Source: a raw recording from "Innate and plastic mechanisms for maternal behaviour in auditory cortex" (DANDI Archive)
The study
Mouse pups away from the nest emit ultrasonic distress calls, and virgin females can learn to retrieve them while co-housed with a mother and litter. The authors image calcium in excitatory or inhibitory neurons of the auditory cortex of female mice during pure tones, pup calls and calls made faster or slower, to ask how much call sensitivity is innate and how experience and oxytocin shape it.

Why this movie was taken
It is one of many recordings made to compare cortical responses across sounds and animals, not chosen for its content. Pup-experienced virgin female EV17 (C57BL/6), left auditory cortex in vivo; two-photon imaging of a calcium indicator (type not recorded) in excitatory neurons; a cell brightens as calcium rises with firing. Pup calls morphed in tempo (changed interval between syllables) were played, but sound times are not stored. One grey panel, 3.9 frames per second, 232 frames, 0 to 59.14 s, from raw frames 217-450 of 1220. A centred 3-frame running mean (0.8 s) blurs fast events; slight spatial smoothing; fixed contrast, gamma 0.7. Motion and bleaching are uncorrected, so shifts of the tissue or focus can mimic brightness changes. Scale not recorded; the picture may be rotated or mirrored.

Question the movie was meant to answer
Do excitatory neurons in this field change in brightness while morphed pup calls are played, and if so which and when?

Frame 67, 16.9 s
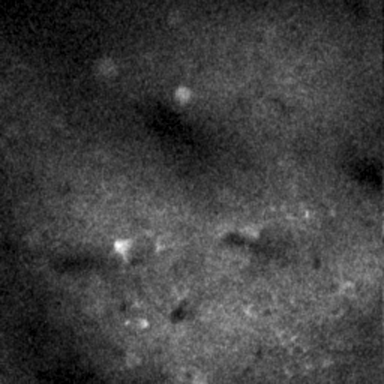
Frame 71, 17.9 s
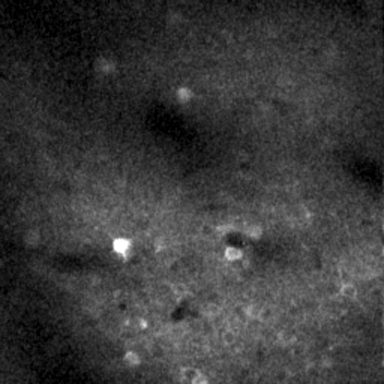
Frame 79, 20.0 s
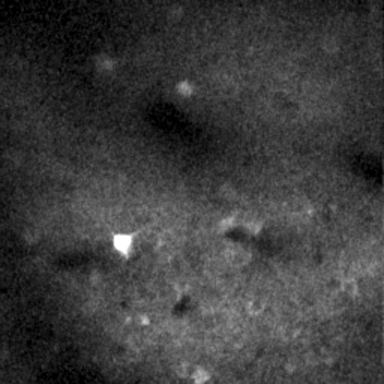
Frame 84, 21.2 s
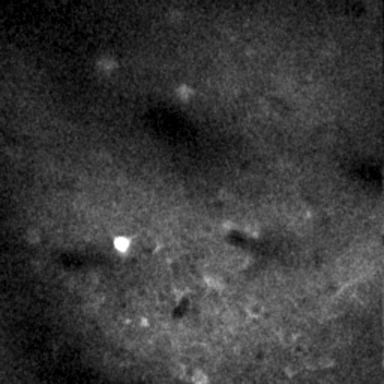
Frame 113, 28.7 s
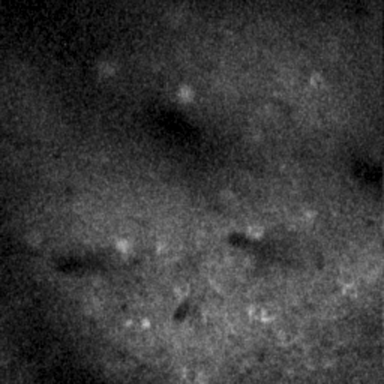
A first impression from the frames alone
One excitatory neuron stays loaded with calcium for about 12 s, although its own earlier flare cleared in about 1 s. Seen: the soma saturates from about 17 s, swells again near 24 s, leaves saturation at about 26 s and is pale at 28.7 s. A third load, from 41.0 s, takes until about 56 s to fade. Its flare near 11 s halved in about 1 s, and other cells here halve in about 0.5-1.8 s. Inference: firing that persists and wanes, perhaps outlasting a sound, would explain this. Established alternatives are slow clearance of a very large load, a strongly buffering or overexpressing cell, or seizure-like hyperactivity of an unhealthy cell. Saturation hides the true peak.

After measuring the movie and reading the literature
A neuron's long glow contains repeated flares
One mouse hearing-cortex neuron stayed bright for about 11 seconds twice while morphed pup calls were being played; it brightened again during both glows and faded more slowly than after its one earlier comparable flare, which suggests continuing activity, although slow clearing of a large calcium load is not ruled out.

What could not be tested comes first: there are no spikes, no sound times, no indicator identity and no unclipped raw values here, so cause and any link to calls remain inference.

One neuron beside a vessel, in the auditory cortex of one pup-experienced virgin female, glows for about 11 s twice, though its earlier flare halves in about 1 s. Both complete loads in the clip behave this way; a third is cut by the clip's end.

The fixed display ceiling clips the soma in both loads and in the flare, and hides a fast fall around 43.5-45.6 s. It makes the plateaus look flatter than they are. It does not make the slow falls, which were measured at little-clipped levels in an annulus around the cell: 2.1 and 2.5 s for the two loads, against 0.5 s for the only comparable flare. The 3-frame averaging blurs events by under a second and cannot add about 2 s to a fall. The excerpt shows 234 of 1220 raw frames, so how typical the loads are is unknown.

Three re-rises with about 1 px of motion or less ride on the loads, at least one in each. A fourth, at 19-20.5 s, overlaps a movement of nearly 5 px. A kernel fitted to the flare alone fails badly on both load tails when no late input is allowed. The profile at matched brightness is the same, which argues against a slow nuclear residue.

Against this reading: the inferred late input shrinks when a slower decay is assumed, from over 80% of slow-phase frames at 0.9 s to 36% and 19% at 3 s. A kernel with a slow part explains much of the tails, though it then misfits the flare, and nonlinear saturation was not tested. The soma looks filled at rest, which could mean overexpression. A large tissue movement preceded one of the two loads.

The same cell shows epochs of 5.4-10.2 s and brief events in the one other call clip, and only 1.3-4.6 s events in the one tone clip. In that other call clip the kernel test does not decide.

The best reading is ordinary: continued, waning activity with re-flares, about 0.7 likely, with slow clearance after large loads the main rival at about 0.2. Field-wide seizure activity is unlikely.

The source paper could not be read; the dataset record does not mention this. The nearest paper opened, PMC7459331, shows sparse cells firing 100-200 ms bursts to trained sounds. What is left as new is only the merging over seconds in one cell.

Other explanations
Slow clearance of a very large load, with memory (saturated buffers or pumps, slow indicator component): about 0.2 as the main cause. For: both loads have the largest peaks; outer pixels fall fast and then slowly; allowing a slow component (30% with a 6 s time constant) cuts the load-tail errors to 256 and 385, better than a single exponential at 483 and 548. Against: that shared kernel then misfits the flare (283, against 59 for the best flare kernel), all these errors are several times noise, and it needs added input for the re-rises. Only linear kernels were tested, so nonlinear saturation remains open. In movie 508 a slow component barely helped (154 against 158), so that movie does not decide. 
Overexpressing, nuclear-filled or unhealthy cell: about 0.15, overlapping with continued activity. For: the soma looks filled at rest while several neighbours are rings. Against: it recovers and gives brief events. An out-of-plane soma can also look filled. 
Movement or arousal as trigger: open for 1 of 2 loads. A motion step of 2.44 px preceded the 40.7 s onset (90th percentile of the clip 1.79); only 0.40 px preceded the 16.7 s onset. 
Field-wide seizure-like activity: under 0.05; the highest correlation with 238 other spots was 0.56. 
Motion or focus making the loads: under 0.05. Focus correlation was 0.83-0.88 in the slow phases, but it fell to 0.72 at 20.5 s, and small shifts occur at the final falls near 27-28 s and 50 s.

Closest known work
Nearest opened: PMC7459331 (passages). Two-photon calcium imaging and loose-patch in awake mice: about 5% of layer 2/3 auditory cortex cells fire high-rate prolonged bursts to a trained sound, 100-200 ms at 50-120 Hz. Same: a sparse, very bright excitatory cell in sound-experienced animals. Differs: those bursts were shown electrically, sub-second and sound-locked. Left as new: only that in one cell, events merge over 5-11 s in two call clips; no spikes or sound times. 
PMC8060029 (passages opened): simultaneous spikes and GCaMP6 in visual cortex; signal grows with spike number. Differs: bursts of more than 5 spikes excluded. 
PMC9699699 (passages opened): nucleus-filled GCaMP cells respond less; long expression widens oscillations in culture. Supports the health rival; no such case in auditory cortex found. 
PMC5604087 (passages opened): brief, large, widespread epileptiform events in some GCaMP6 lines. Differs: field-wide and brief. 
PMC8387235 (passages opened): same laboratory; photometry and single units for pup calls; nothing on long single-cell epochs in the passages read. 
PMC2214813 (not opened; search result only): sparse sound responses in unanaesthetised auditory cortex.

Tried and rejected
First registration failed on an argument, redone. 
Two soma templates gave different peak sizes, so no peak size is quoted. 
Never-clipped pixels were mostly dim outskirts, sensitive to motion, and gave no usable matched-level comparison; the 13.3 s rise was small in them (258 to 334). They briefly suggested that processes cleared faster than the soma; matched ring profiles rejected that. 
Trial timing: folds at 20 and 40 frames were borderline with disagreeing phases in the call movies; only tones gave a clear period, 5.12 s. 
Some 508 crossing times in a check were wrong (segment ended above the level); a check replaced them. 
In 508, falls from 1700 to 1300 units took 0.3, 0.5 and 1.3 s for three brief events and 2.3 s for the load near 30 s; the other epochs contain re-flares in that range, so give no clean fall. The contrast there is smaller than in the main clip. 
A kernel fit to 508 did not separate single from double exponential. 
Movement before onset: not a general explanation, since large steps preceded 2 of 5 tested onsets in the main clip (2.1 and 40.7 s) and 0 of 7 in 508.

